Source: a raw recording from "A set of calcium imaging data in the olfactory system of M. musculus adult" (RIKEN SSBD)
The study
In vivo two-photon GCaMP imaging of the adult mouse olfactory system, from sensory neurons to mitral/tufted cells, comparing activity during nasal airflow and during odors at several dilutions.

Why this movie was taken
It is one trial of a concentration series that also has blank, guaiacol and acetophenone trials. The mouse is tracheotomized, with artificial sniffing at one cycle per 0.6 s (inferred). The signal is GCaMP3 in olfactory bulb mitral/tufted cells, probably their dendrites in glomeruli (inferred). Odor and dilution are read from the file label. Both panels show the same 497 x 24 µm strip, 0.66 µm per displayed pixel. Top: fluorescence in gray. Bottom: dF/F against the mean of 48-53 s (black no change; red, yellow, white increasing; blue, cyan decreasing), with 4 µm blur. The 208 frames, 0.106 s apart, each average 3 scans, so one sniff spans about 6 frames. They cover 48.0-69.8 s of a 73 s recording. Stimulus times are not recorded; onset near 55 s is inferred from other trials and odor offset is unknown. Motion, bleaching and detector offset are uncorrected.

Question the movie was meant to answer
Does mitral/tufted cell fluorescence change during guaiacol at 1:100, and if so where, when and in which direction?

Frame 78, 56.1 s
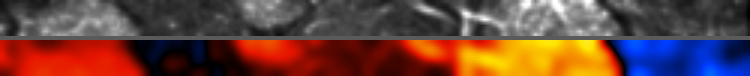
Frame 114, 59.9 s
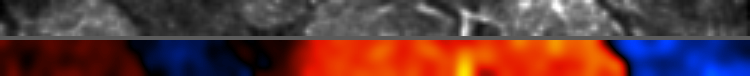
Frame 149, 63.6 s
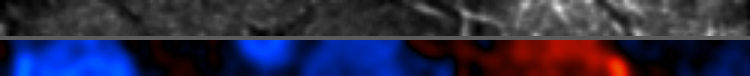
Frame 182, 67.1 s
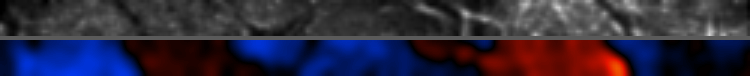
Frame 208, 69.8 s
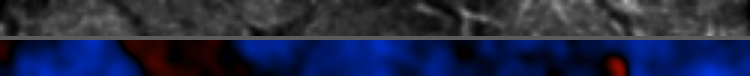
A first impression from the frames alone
Adaptation during odor does not predict the after-effect across three kinds of excited glomerulus. The patches fade almost completely and then undershoot deeply. Mid-strip neuropil barely fades, with sniff peaks near 40% until 61 s, yet it still undershoots by about 10-16%. The strongest glomerulus loses over half its excitation but stays above baseline and keeps its rhythm. Neither response size nor degree of fading ranks the after-effect, so the summary's idea that deficits simply follow prior excitation is incomplete. At least two processes seem needed, such as adaptation of odor drive and a separate lasting loss of airflow drive, or receptor-specific odor clearance on top of a common deficit.

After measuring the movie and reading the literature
Strongest glomerulus keeps odor timing after strong odor
In one trial in one mouse, after strong guaiacol the strongest-responding spot in the olfactory bulb stayed active at its odor timing for about 8 s while two bright neighbors went quiet and drifted back toward plain-air timing, so its preserved rhythm does not show that it escaped the after-effect.

Tests that would prove the cause, an odor sensor at the nose, sensory-terminal imaging and same-dose repeats, could not be run. This is one trial per condition in one mouse.

The first reader's numbers hold. After guaiacol 1:100 two bright patches fade to just below baseline during odor and undershoot by 23-26%; the mid-strip holds +26% and undershoots by 16%; the strongest glomerulus falls from +77 to +28% and stays above baseline. Subtracting black level narrows the patch and mid-strip difference (-43 to -44 against -35%).

Undershoot does not require fading: all 7 region-trials that faded by 0.12 or less undershot, excepting a bright edge that stayed high in three more. Size and fading rank the undershoot poorly over 14 non-independent region-trials, but at 1:300 fading ranks four regions perfectly, so the ranking claim is weak.

What changes the reading is timing. The strongest glomerulus keeps a rhythm, but not its airflow rhythm. In 11 of 11 overlapping two-sniff windows after odor it is closer to odor phase; before odor, 0 of 10; 30 of 30 tiles agree. It runs 72 degrees early (odor 65 early). The left and cap patches are odor-like in 3 and 1 of 11 windows and drift back toward airflow phase. The effect is not unique: two dendrites behave like the strongest glomerulus, and the mid-strip is ambiguous. It grades with concentration: 8 of 11 windows at 1:300, 0 of 11 at 1:900, where this glomerulus undershoots too.

I infer a general loss of airflow drive, with odor drive outlasting the stimulus in the strongest glomerulus at high concentration. Against it: at 1:300 phase remains odor-like after the mean has dropped below baseline, dendrites need negative airflow weights, and the bright edge fits neither part. A phase advance caused by adaptation remains open.

Could processing make it? Three-scan averaging leaves about 5.7 frames per sniff, enough for phase; both panels agree; blur and region averaging are unlikely given the tiles. The phase value depends on the assumed period (-51 to -102 degrees), its distance from airflow phase does not vanish. The excerpt ends at 69.8 s, so full recovery is unseen.

The nearest opened paper, PMC13066794, reports lasting suppression of glomeruli after odor; PMC8059884 reports slow, concentration-dependent input. Sniff phase after odor is what I did not find, but the likely source paper was unreadable and may plot these traces.

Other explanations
For the strongest glomerulus:
- Adaptation that advances the phase of a surviving airflow response (about 25%): for, odor-like phase at 1:300 outlasts the raised mean; against, the patches adapt most and drift back toward airflow phase. Not excluded.
- Airflow drive spared in this glomerulus, the first reader's dissociation (about 7%): for, amplitude 1.26 of baseline; against, odor phase in 11/11 windows and undershoot at 1:900.
- Artefact (about 8%): motion at most 0.15 px; interior and right half agree and 30/30 tiles agree, so edge bleed-through is unlikely as the whole cause. A wrong sniff period (0.598-0.602 s) moves the post-odor phase between -51 and -102 deg but never to airflow phase.
Separately, for the deficit: peripheral adaptation against bulb inhibition cannot be told. Glomeruli suppressed during acetophenone rebound slightly (+4 to +8%), so undershoot follows excitation there.
Source of any lingering odor (mucus, tubing, receptor shut-off) cannot be separated.

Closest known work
Nearest: PMC13066794 (passages opened). Same: mouse glomeruli excited by odor are suppressed afterwards, and post-odor activity lasts. Differs: fixed concentrations, and no sniff-phase analysis in the passages read. Left as possibly new: concentration-graded sniff phase after odor.
PMC8059884 (passages opened). Same: adapting, sustained and slowly ending glutamate input that differs by glomerulus and concentration; odor sorption or clearance proposed. Differs: no after-odor phase in the passages read.
PMC4585128 (passages opened). Same: habituation independent of response size, attributed to the periphery. Differs: tests odor responses a minute later.
PMC13116878 (passages opened): basal glomerular activity is partly airflow-driven.
PMC3027679 (search abstract only): nasal flow reshapes odor response.
Lecoq 2009 was not found.

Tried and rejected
Ranking undershoot by response: 14 non-independent region-trials without dendrites, Spearman peak 0.16-0.18, integral 0.37-0.46, late level 0.38-0.42, fading -0.28 to -0.30. With dendrites (22) peak, integral and late level reach 0.53-0.76, positive, so larger responses go with less undershoot; fading -0.01. At 1:300 fading ranks 4 of 4 regions perfectly (-1.00), against the first reader's claim in that trial; n = 4. Rhythm retained tracks undershoot (0.86-0.94) but is not an independent predictor.
Mid-strip as plain neuropil: rejected as unlikely, since acetophenone 1:2700 drives it to +97% (gray).
Linear decomposition: ill-determined where phases nearly coincide (mid-strip and right region at 1:900 and others).
Right region as timing clock: it drifts, so each region was referred to its own baseline. Odor-like counts are meaningless where the phases nearly coincide (blank, right region).

